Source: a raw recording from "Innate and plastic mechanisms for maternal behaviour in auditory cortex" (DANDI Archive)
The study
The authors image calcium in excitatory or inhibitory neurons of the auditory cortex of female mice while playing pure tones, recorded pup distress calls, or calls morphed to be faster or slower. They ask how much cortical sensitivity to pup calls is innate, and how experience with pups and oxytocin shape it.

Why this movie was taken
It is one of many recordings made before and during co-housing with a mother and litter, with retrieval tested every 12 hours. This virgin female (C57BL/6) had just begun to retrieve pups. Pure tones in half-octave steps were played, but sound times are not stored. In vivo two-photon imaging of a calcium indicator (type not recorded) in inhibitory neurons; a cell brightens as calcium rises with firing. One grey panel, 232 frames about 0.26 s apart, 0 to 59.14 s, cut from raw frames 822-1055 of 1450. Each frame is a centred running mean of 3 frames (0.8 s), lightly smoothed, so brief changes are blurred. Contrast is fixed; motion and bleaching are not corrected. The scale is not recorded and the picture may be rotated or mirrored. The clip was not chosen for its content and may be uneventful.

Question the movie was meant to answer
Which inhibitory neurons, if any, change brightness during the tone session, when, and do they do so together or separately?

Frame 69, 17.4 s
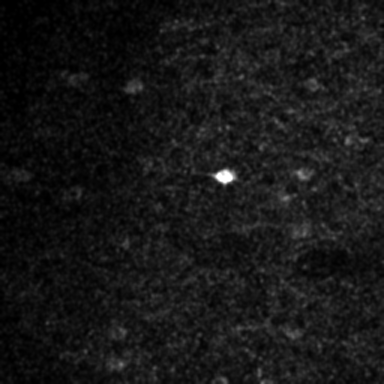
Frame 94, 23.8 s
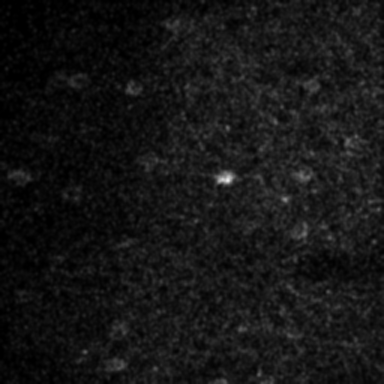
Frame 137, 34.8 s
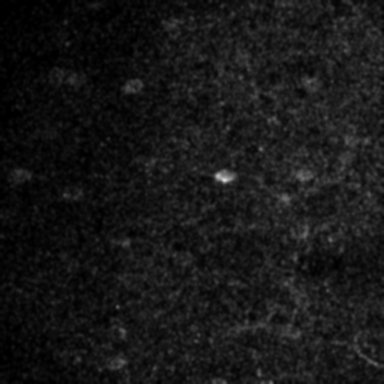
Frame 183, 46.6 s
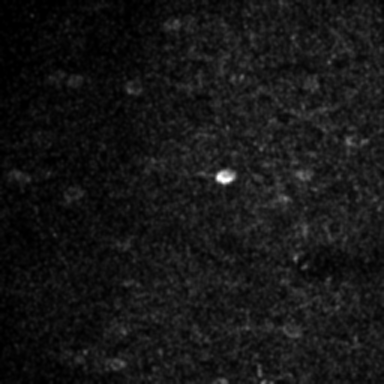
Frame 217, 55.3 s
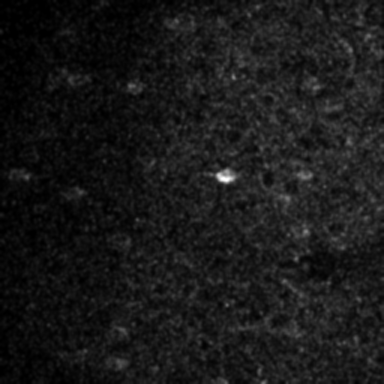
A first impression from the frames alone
Processes of inhibitory neurons surge together six times on a roughly 5.1 s grid, with little matching change in most cell bodies. Seen: surges peak near 9.7, 15.1, 30.5, 35.6, 40.7 and 55.8 s, relight largely the same neurites, and are much weaker in the vessel. Their size stays about 1.75 to 2 times rest with no obvious decline. Inference: shared input paced by the tones is likely. Calcium in processes with little in most visible somata suggests subthreshold dendritic input, or axons and dendrites of cells outside the plane. A tone-triggered movement could share the rhythm.

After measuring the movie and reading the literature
Tones light inhibitory nerve fibres more than bodies
In the hearing cortex of two mice, the mesh of fine inhibitory nerve branches brightened at 20 of 21 beats belonging to four steps of a hidden nine-step sequence, probably tones, while most visible cell bodies did not clearly follow.

What cannot be tested comes first. No tone times, tone frequencies or behaviour are stored, depth motion cannot be measured directly, and no branch was traced to its body. Sound as the cause is therefore inferred.

What is seen is firm. Six of six listed surges are there, 1.6-1.8 times rest, on a 20-frame (5.12 s) grid. Three sampled processes brighten in 6 of 6 and at 0 of 4 silent slots. A seventh rise, at 3.6 s, lies off the grid with an unrelated pattern and lights cell bodies.

Counted in raw frames, 26 of 30 surges in four tone movies from two mice peak at phase 0-3 of a 20-frame clock; two pup-call movies show no such rhythm. Because the clips were cut at different points, neither excerpting nor running means could produce a shared phase.

The skipped beats are informative. Position in a nine-slot cycle predicts which slots surge: steps 2, 3, 4 and 7 in 20 of 21 slots, steps 1 and 5 in 0 of 10, the other steps mixed. Steps picked in one mouse predict the other: 10 of 12 against 0 of 11, and, less cleanly, 10 of 11 against 4 of 11. Prediction between the two NV28 movies is weaker (6 of 7 against 2 of 4). The mice's average nine-step profiles correlate at 0.61, which alone is not significant. Nine half-octave tones in fixed order, eight times, would fill 1,440 of 1,450 frames. I infer frequency-selective tone responses in these two mice.

Movement is less likely but not closed. In-plane shift is unrelated and as large at silent slots. Two depth proxies were ambiguous: apparent vessel area grew at 6 of 6 surges, but also at 2 of 4 silent slots, and one of four static bodies changed appearance; a brighter surround could do both. Tones can evoke tuned whisking (PMC13326863), so arousal remains possible.

The branch-body contrast is relative. In this movie 8 of 25 soma-sized objects rise beyond their surround; over four movies 24 of 113 rise and 10 fall. Axons and dendrites of responsive cells outside the plane suffice. Subthreshold dendritic calcium is untested.

The nearest opened paper, PMC7269667, already shows that auditory neuropil can carry frequency preference, as a contaminant. What remains is a case in inhibitory-labelled processes, plus a recovered trial clock and order that a stimulus log could confirm. The source paper could not be opened.

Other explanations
1. Tone-triggered axial movement, about 7% as main cause. For: tones near best hearing evoke whisking and twitches (PMC13326863, opened); apparent vessel area rose at 6 of 6 surges (15-314 pixels, sd 141) though also at 2 of 4 silent slots (227-271); one of four dim static somata (BL1) lost template match with neuropil brightening (r -0.52). Both proxies are also altered by brighter surround, so they cannot decide. Against: the other three somata r -0.10 to 0.08; in-plane shift unrelated (r -0.06, -0.15; speed 0.05) and as large at silent slots; off-grid 3.6 s event looks different; one neurite is slot-specific.
2. Sound-driven arousal or movement signal reaching cortex neurally, about 10%. For: can be tone-selective and shared across mice. Against, weakly: step 8 works in 2 of 2 slots in NV28 and 0 of 2 in NV25. No behaviour data; not excluded.
3. Laser, detector, averaging or clip-cutting artefact, under 2%. Running means widen and blur surges but cannot create a 20-frame clock or nine-step memory; clips start at different raw frames (822, 765, 1136, 75) yet share phase; pup-call clips processed likewise lack it. Bright soma dF/F 0.01 against 1-3 in neurites.
4. Spontaneous network rhythm, under 2%. Against: absolute phase and order shared over movies and mice.
5. Dendritic calcium without somatic spiking in the same cell, about 10% as a major part. Needs a process traced to its soma: 0 traced. Against: 24 of 113 soma-sized objects over four tone movies rise with the surges, so somata are not generally silent.

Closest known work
Nearest: PMC7269667 (opened): ferret and mouse A1 two-photon; neuropil contamination can change a soma's best frequency and introduce apparent tonotopic order. Same: sound-tuned neuropil. Differs: treated as contamination, not inhibitory-only. Left as new: inhibitory-labelled processes, and the recovered clock and nine-step order in these recordings.
PMC5614559 (opened): tuned thalamic boutons in mouse auditory cortex. Differs: excitatory afferents.
PMC13326863 (opened): pure tones evoke whisking and some auditory cortical neurons are modulated with it. Supports rivals 1 and 2. Differs: somata.
PMC6428725 (opened): CA1 interneuron dendrites show spreading and localized calcium events. Differs: no sound; dendrites traced to somata.
PMC7804939 (opened): somatic imaging in mouse A1 with interneurons marked; background subtracted. Differs: processes not studied.
PMC8387235 (opened): pseudo-random tones at 0.5-1 Hz to locate auditory cortex; not this protocol.

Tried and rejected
Vessel boxes in checks missed the lumen; replaced by a dark-pixel mask. Same-tone pair 43/52 has pattern r = 0.50, no higher than different-tone pairs (0.30-0.53), so tone-specific whole-field patterns are not shown. Cross-mouse nine-step profile correlation 0.61, p = 0.08, not significant. Step 6 or 0 surged in 2 of 5 NV28 slots, both in one movie with 7-frame averaging. Slots are thresholded at > 0.3, a post hoc cut. Two axial-motion proxies were ambiguous. Pup-call movies have a different stimulus timetable, so they control for the clock, not for responsiveness to sound; largest values 1.18-1.19. Six literature searches found no direct match for tuned inhibitory neuropil.

